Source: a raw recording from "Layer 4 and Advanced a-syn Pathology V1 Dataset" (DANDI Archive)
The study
Alpha-synuclein preformed fibrils, which seed Lewy-like aggregates, were injected into mouse primary visual cortex (V1), and neuronal calcium was later imaged there in vivo, in layer 4 at 3-6 months and in Thy1-jRGECO1a mice at 11-13 months.

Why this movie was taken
It is one of many recordings made to follow V1 activity, here at the advanced stage. Live Thy1-jRGECO1a mouse 1160, 11 months after injection; the file does not say whether it received fibrils or was a control. The run is labelled DG, read as drifting gratings; stimulus times are not stored. Two-photon imaging of jRGECO1a, a red calcium indicator in excitatory neurons that brightens when they fire; it does not label aggregates. Left: fluorescence. Right: rise above baseline (dF/F against each pixel's 30th percentile), black 0% to white +45%; fine speckle is noise and embossed edges are tissue motion. Excerpt of raw frames 401-1000 of 1500 (10 Hz), 4 averaged per frame: 150 frames, 0.4 s apart, 0-59.6 s on the clip's own clock. Frames were rigidly aligned (largest shift 4 px) and smoothed in time and space, so brief or weak events are blurred. Bleaching is not corrected. Scale not recorded; the picture may be rotated or mirrored. The clip was not chosen for its content and may be uneventful.

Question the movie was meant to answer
During the visual stimulation run, do cells or the wider field change in brightness, and if so where, when and how synchronously?

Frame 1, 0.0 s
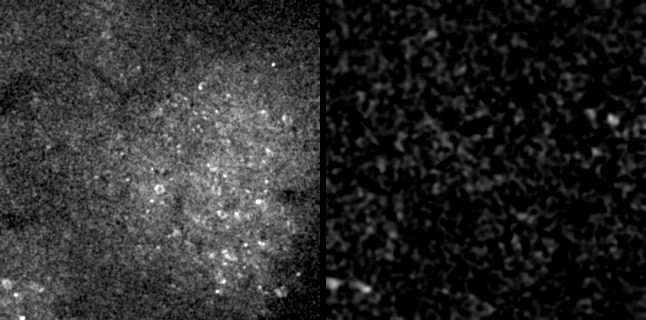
This is primary visual cortex of a living mouse, where excitatory neurons carrying the Thy1-driven indicator jRGECO1a sit in a mesh of dendrites and axons. When a neuron spikes, voltage-gated channels admit calcium, jRGECO1a binds it and brightens, and the signal fades as calcium is cleared; in V1 of lightly anesthetised mice the half-decay after the last response peak was only about 0.1–0.2 s in Thy1-jRGECO1a lines and 0.4 s after viral delivery [PMC6181368]. In healthy V1, many neurons prefer particular grating orientations, so drifting gratings normally recruit different subsets in turn. The study asks whether such activity changes when seeded alpha-synuclein aggregates are advanced; this animal's treatment is unknown, and aggregates are not visible here.

At the start, the network is mostly quiet, with sparse activity. A few cell bodies appear as rings, as expected when the indicator fills cytoplasm but spares the nucleus, within diffuse neuropil glow. The many compact bright puncta may be processes, small somata in section, or indicator trapped in lysosomes, known for jRGECO1a [PMC4846379]; resting brightness alone does not mean firing. Local calcium is raised at a ring-shaped cell on the flank of the bright patch and at cells in the separate corner cluster, probably from recent spiking. The remaining field shows only noise-like speckle, with no field-wide rise, though a stimulus cannot be assigned to this moment.

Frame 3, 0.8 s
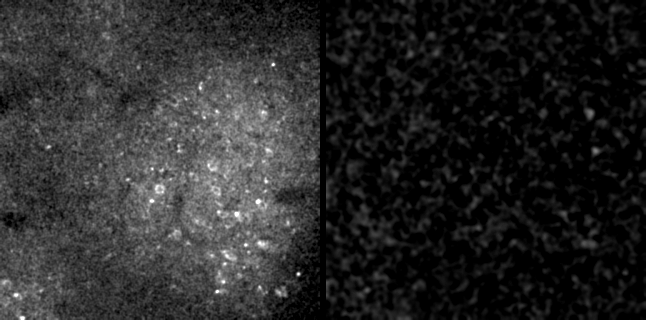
The few raised calcium signals subside without a visible network response. In the corner cluster, the signal falls by about half within 0.4 s and is nearly lost in the speckle by 0.8 s. That pace fits calcium being pumped out and buffered after a short burst, with jRGECO1a releasing its calcium. The ring-shaped flank cell loses its signal within 0.4 s, while a neighbour nearer the patch centre stands out at 0.4 s and weakens by 0.8 s, so these two cells are not rising and falling in step.

Some of this may not be firing. The flank cell's ring also fades from the fluorescence image, and several puncta elsewhere appear or vanish together, as if the brain shifted slightly in depth. The earlier attribution to spiking is therefore less secure, especially for the flank cell. The drop in background speckle is probably temporal smoothing at the clip's start, rather than a quieter neuropil.

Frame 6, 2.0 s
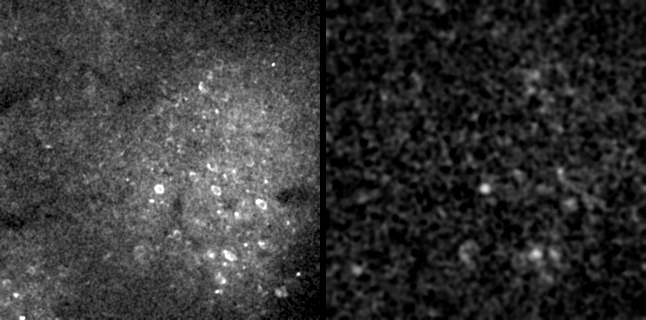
Activity now reappears in a scattered group of neurons, one after another. A ring-shaped neuron on the patch's inner flank leads: its calcium signal emerges at 1.2 s, strengthens at 1.6 s and is still high at 2.0 s. It was already in focus and brightens before its surroundings change, so repeated spiking probably keeps calcium entering faster than it is cleared. A cell in the lower patch follows from 1.6 s, then its neighbour and a fainter ring-shaped cell beyond the patch edge join by 2.0 s. Recruitment staggered over about 0.8 s would fit either a stimulus engaging differently tuned cells or spontaneous firing.

The late joiners are less certain: at 2.0 s several somata sharpen into rings while some puncta dim, suggesting the tissue shifted in depth. The thin line near the vessel could be an active dendrite or a motion edge. Likewise, the weak, widespread rise in background could be neuropil input or movement.

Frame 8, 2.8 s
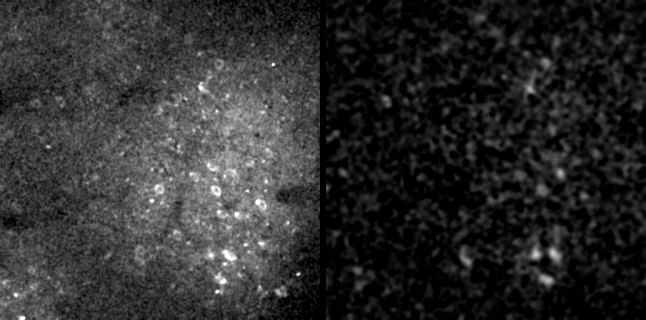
The active set is changing membership while the whole field goes through a brief rise: the neuron that led falls quiet and the lower group keeps going. The inner-flank cell loses much of its calcium signal by 2.4 s and sinks into the speckle by 2.8 s. Its ring dims but stays in focus, so spiking probably stopped and calcium was cleared, which strengthens the earlier reading of a real burst.

In the lower patch, both neighbours stay raised, the second strengthening at 2.4 s, and a third site just beyond them builds through 2.8 s. This persistence makes the second cell's response more convincing than it looked at 2.0 s. Nearby cells that share input could fire together like this, though a shared stimulus cannot be shown.

A cell at the patch's upper edge rises about as far above its surroundings as the lower group (about 25% at 2.4 s), so the response is not confined to neighbours, and a ring-shaped cell near the patch centre joins at about 17%. The faint outer ring shrinks to a crescent, suggesting displacement as much as calcium, and the line near the vessel fades. The field as a whole stands 4–5% above baseline at 2.0–2.4 s, rather more in the labelled patch, and has halved by 2.8 s. Neuropil therefore probably received a short shared input that accompanied the cells' firing.

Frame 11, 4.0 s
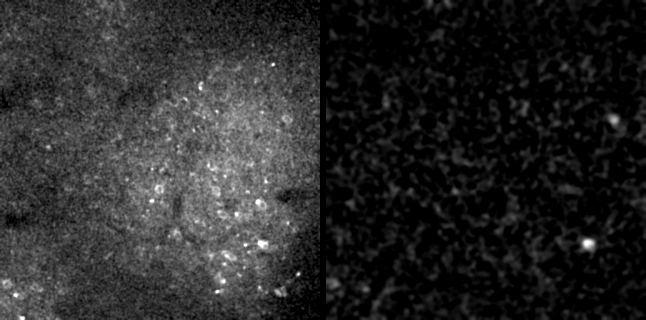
Activity passes to two other neurons while the lower-patch group goes quiet, so sparse firing continues after the wider rise has ended. The field returns to baseline by 3.2 s. One lower-patch neighbour drops with it, while the other and the third site keep most of their excess over the surroundings at 3.2 s and fade by 3.6–4.0 s. The group therefore does not switch off as one. As they fade, a cell on the outer side of the lower patch rises from almost nothing at 3.2 s to a strong calcium signal at 3.6 s, and it is brighter still at 4.0 s. A small ring-shaped neuron at the upper outer edge of the patch emerges faintly at 3.6 s and clearly at 4.0 s. The first cell was already visible and keeps climbing while its surroundings hold steady, so repeated spiking is the likely cause; the ring was barely visible before, so refocusing may contribute.

Several other rings fade by 3.6 s, including one near the patch centre. Calcium falling at the end of their response would do this, and so would a depth shift back; the frames do not separate the two. Neuropil shows no rise matching the two late cells.

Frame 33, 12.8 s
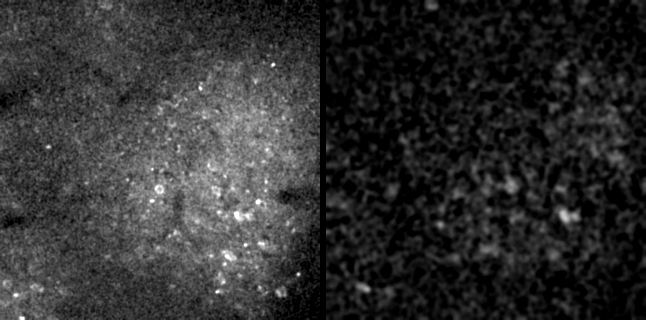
The network alternates between quiet and brief, partly synchronous episodes, so "sparse and out of step" is no longer the full picture. The two neurons active at 4.0 s have lost most of their signal by 4.8 s, as a cell on the outer flank takes over alone, reaching almost 50% above its surroundings at 5.2 s; the thin line running from it is probably an active dendrite. The whole field then rises about 5% at 6.0 s, with the inner-flank ring, the upper-edge cell and the corner neuron raised, and returns to baseline by about 7 s.

A second rise peaks at 10.0 s (about 4%), and by 10.4 s several cells are raised together: a ring at the patch's upper edge, two near its centre, one on the outer flank and one lower down. They weaken by 11.2–11.6 s as the field dips about 3% below baseline. Different cells follow: a faint one beyond the inner flank at about 12.0 s, then a neighbouring pair in the lower-central patch at 12.8 s as the wider glow returns.

These rises, with the one at 2 s, are spaced by about 4 s, so shared input to neurons and neuropil is likely, and repeated visual stimulation is a good candidate. A depth shift probably contributes to some cells, since the upper ring came into view while the inner-flank ring dimmed, so synchrony of individual cells remains provisional.

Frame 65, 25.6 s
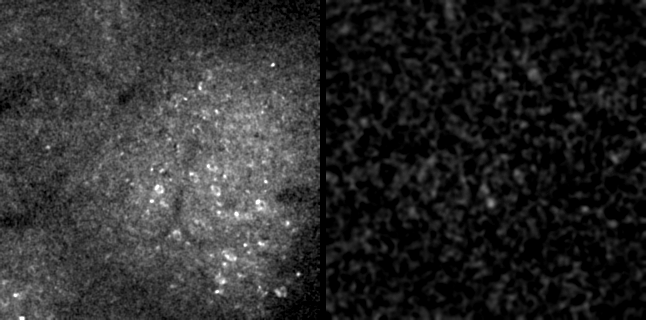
The cortex goes through three strong episodes, at 13.6, 18.0 and 22.0 s, and then falls unusually quiet. At 13.6 s the field rises about 9% with an upper outer cell, lower-patch cells and corner cells raised together. A smaller surge at 16.4–16.8 s, with outer-flank and vessel-side cells bright, runs into the largest response so far: at 18.0–18.4 s the field stands about 14% above baseline and the greatest number of cells are raised at once, including an outer-flank ring, a lower inner-flank cell, an upper-patch cell and the central ring. After a shoulder at 20.8 s with other cells, the 22.0 s episode (about 10%) recruits roughly half as many, led by the central ring-shaped neuron, its small neighbour and a cell by the lower end of the dark vessel.

The wider rise is gone by 23.2 s while the central and vessel-side cells are still elevated. Since jRGECO1a normally halves within a few tenths of a second, they probably kept firing for a while rather than merely clearing calcium slowly. The three peaks continue the spacing of about 4 s, which favours a repeated visual drive for episodes that involve most of the field.

By 24.0 s almost the whole field sits below baseline, by about 6% in the labelled patch and 4–5% outside it. Withdrawal of neuropil input could explain this, and so could blood absorption; two-photon imaging of an activity-independent marker in V1 also darkens when gratings appear [PMC12119086]. By 25.6 s the field has recovered, with only weak signals beside the inner-flank ring and at the upper edge.

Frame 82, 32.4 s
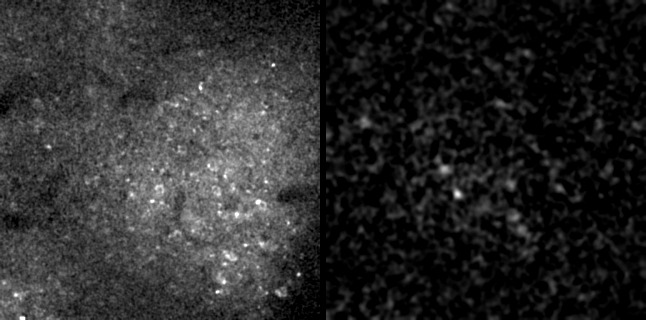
The network passes through two modest episodes, then a sharper local one whose neuronal origin is doubtful. The whole field rises about 5% at 26.0–26.4 s, and the inner-flank ring responds strongly, reaching nearly 30% above its surroundings at 26.4–26.8 s with a lower-patch cell also raised; it outlasts the wider signal slightly, so its own spiking is likely. A weaker field-wide rise (about 4%) follows at 30.0 s with only modest cell signals. As it fades, a ring-shaped outer-flank neuron brightens and stays raised through 31.2 s; that persistence in a cell already in focus probably reflects its own spiking. Both wide rises keep the spacing of about 4 s.

After near-quiet at 31.2 s, several sites rise together at 32.0 s: two beyond the inner-flank ring, others beside the central vessel and lower down. By 32.4 s the upper inner-flank site has weakened while its neighbour stays strong. This group comes only 2 s after the last wide rise and the field barely follows, by under 2%. Shared input could explain it, but the central ring has lost its outline and pale tissue has appeared beside the dark vessel. Refocusing is therefore at least as likely, and this group is poor evidence for synchronous firing.

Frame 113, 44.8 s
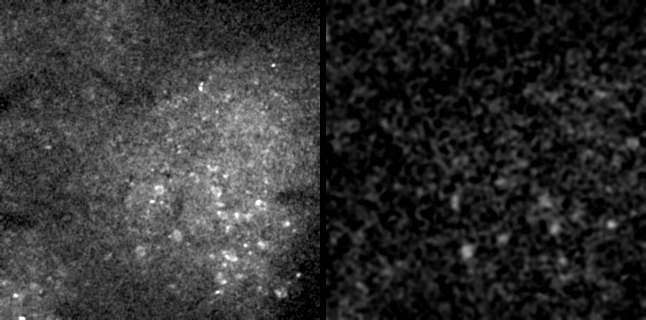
The cortex responds in three wide episodes of increasing size, and the last lasts longest. At 34.0 s the field rises about 4–5%, with the inner-flank ring and a lower-patch cell bright; the lower cell stays raised to 34.8 s. Between wide rises the central ring brightens at 36.4–36.8 s with little change around it, so that cell can fire on its own. At 38.0 s the field rises about 9%; the inner-flank ring, the cell by the vessel and a lower-patch cell are raised, and the inner-flank ring stays high to 38.8 s.

The third episode holds the field about 10–11% above baseline from 41.2 to 42.4 s. Sharp calcium signals appear first in the lower patch, near the centre, along the upper patch and at the outer edge. By 42.4 s many of these have faded, while the central ring, raised since 41.2 s, peaks with its small neighbour, which joined at 42.0 s; probably this is the pair active at 22.0 s. A lower inner-flank cell outlasts them to 43.2 s, consistent with its own spiking.

Shared input reaching neurons in sequence explains this well, and the unchanged spacing of about 4 s favours gratings over irregular arousal, though movement could still add to it. The field returns to baseline at 43.6–44.4 s, without the deep dip seen at 24.0 s. At 44.8 s it is rising again, with weak lower-patch signals; inner-flank cells look fuller as the central ring dims, so refocusing probably contributes.

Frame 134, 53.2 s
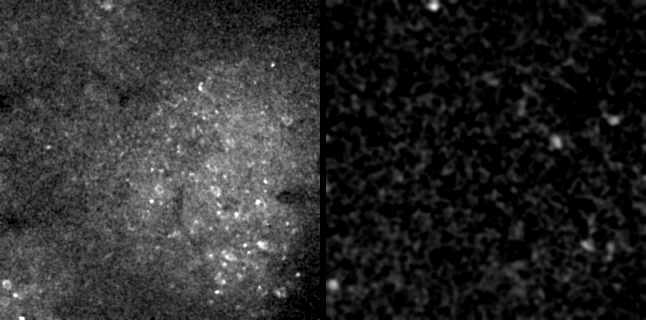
The cortex completes another strong episode, falls into its deepest quiet so far, and then responds again in a staggered relay. At 45.6–46.0 s the field stands about 11% above baseline, as high as at 42 s. Lower-patch and lower inner-flank cells lead, then the corner neuron and the central neuron's small neighbour at 46.0 s, and an outer-flank ring that peaks at 46.8 s as the field subsides. By 48.0–48.8 s the field is about 6% below baseline, more in the labelled patch.

By 49.6 s the upper-edge cell and the central ring-shaped neuron brighten sharply, reaching about 46% and 31% above their surroundings, before the field peaks at 50.0 s (about 7%). By 50.4 s the central cell is fading and an outer-flank cell has joined. A ring-shaped corner neuron, already rising at 48.4–49.2 s while the field was still dark, peaks at about 76% near 50.4 s and stays high through 51.6 s. This outlasts the wider rise, so prolonged spiking is likely. It nearly returns to its surroundings by 52.8 s and is rising again at 53.2 s, so this is a second bout rather than one lasting signal.

As the field settles, a lower-edge cell and an upper outer ring peak near 52.0–52.4 s; an upper-central cell and a distant cell beyond the patch stand out by 53.2 s. Some lower-left rings have vanished since 44.8 s and the central vessel is sharper, so refocusing contributes, especially for the outer ring. The wide rises at 45.6 and 50.0 s keep the spacing of about 4 s, which suits a paced visual drive; the relay among cells adds timing of its own.

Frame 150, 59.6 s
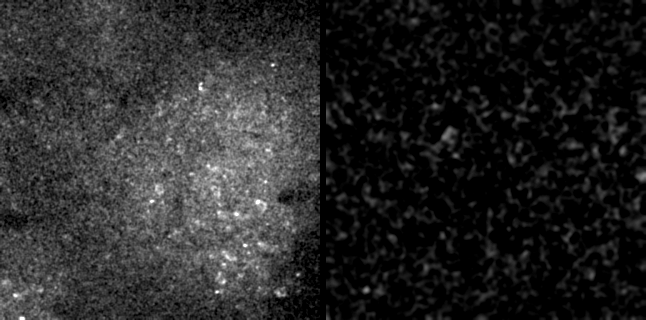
The cortex goes through two more wide rises with a deep dip between them, and in the second a single neuron leads the field. At 53.6–54.0 s the field rises about 6%; the corner neuron peaks first, at 53.6 s, and the upper-edge cell follows at 54.4 s. By 55.6–56.0 s almost everything, including dimly labelled tissue, is well below baseline while many rings stay sharp. The fall is about 7% in the labelled patch and 5% outside it, so lost neuropil input or blood absorption fits better than defocus or a change of light level.

The upper-edge cell brightens again from 56.8–57.2 s, with faint spokes that may be calcium in its dendrites, and peaks near 57.6 s, when the field has barely risen. The diffuse rise reaches its height only at 58.0–58.4 s, as the corner neuron and some lower-patch cells join and the upper-edge cell fades. Spiking in sequence under shared drive is plausible. By 59.6 s the field is quiet apart from weak sites beyond the inner flank and at the outer edge.

The field returns close to its starting level, so bleaching is negligible. This last rise is the fifteenth in a row spaced by about 4.0 s since 2 s. Such regularity makes a repeated visual stimulus the most likely pacemaker, even though its times are not stored, while the cells that join change from rise to rise. Nothing here can be attributed to pathology.

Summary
In V1, excitatory neurons admit calcium when they spike; jRGECO1a reports this in cell bodies and, more diffusely, in neuropil. Throughout the minute the whole field brightens in fifteen rises, spaced 4.0 s apart on average (3.6–4.4 s at this sampling), from 2.0 s to 58.4 s. Their size varies from about 4% to 15%: the largest are at 18.0 s (about 15%), 41.2–42.4 s and 45.6 s (about 11% each), 22.0 s (10%), 13.6 s and 38.0 s (9% each). Each rise recruits a different, loosely synchronous set of cells, and more cells join the larger rises. Some cells also fire between rises, for example an outer-flank cell at 5.2 s and the central ring at 36.8 s. Many somatic signals last one to two seconds, longer than jRGECO1a needs to fade in V1 (half-decay about 0.1–0.4 s, PMC6181368), so they probably reflect continued firing; the corner neuron stayed raised from 48.4 to 52 s and rose again by 53.2 s. The field fell about 6% below baseline near 24, 48.4 and 55.6 s.

Bleaching is negligible. Slow focus changes made some rings and puncta appear or vanish, so single cells that were not in focus beforehand are less secure.

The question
Largely answered. Both single cells and the wider field change brightness. The field changes almost simultaneously everywhere, within the 0.4 s sampling, though more in the labelled patch than outside it. Cells share an episode but often peak 0.4–1 s apart, and membership changes. The clearest cellular responses are the central neuron and its small neighbour (22.0 and about 42 s), the central neuron with the upper-edge cell (49.6 s), the inner-flank ring (26.4 and 38 s), and the upper-edge cell before the wider rise (57.2–58.4 s). The same 4 s rhythm appears in another grating run from this mouse and in grating runs from three other mice, but not in this mouse's spontaneous run a month later. The rises are therefore very probably driven by the visual stimulus, although its onsets are not stored and the exact delay is unknown. Without treatment information, nothing here can be attributed to alpha-synuclein.

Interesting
1. The field follows every 4 s cycle while single cells follow only some. In other V1 recordings, neuropil answers gratings more reliably than neighbouring cell bodies (PMC5519560), which fits. Sure of the rhythm; fairly sure of its visual cause. Smaller surges in between (16.4, 20.8, 32.0 s) could be internal, or movement for the last. Test: align to recorded grating onsets, with pupil and running.

2. The central neuron responds near 2.4, 10.8, 16–19, 22, 36.8, 42 and 49.6 s but not near 6, 14, 26, 34, 38 or 46 s. Its neighbour joins near 14, 22, 42 and 46 s, not at 49.6 s. Overlapping but different orientation tuning could explain this. Fairly sure of the difference, unsure of tuning. Test: repeated, randomised orientations with depth-corrected traces.

3. Deep dips follow some episodes, even in dimly labelled tissue while rings stay sharp. They are deeper in the labelled patch, so a simple change of light level fits less well. Blood-volume increases could contribute: V1 tissue with an activity-independent marker also darkens during gratings (PMC12119086). Withdrawal of neuropil input is the other candidate. Low confidence. Test: image a calcium-insensitive red label and vessel diameter simultaneously, comparing fibril-injected and control mice.

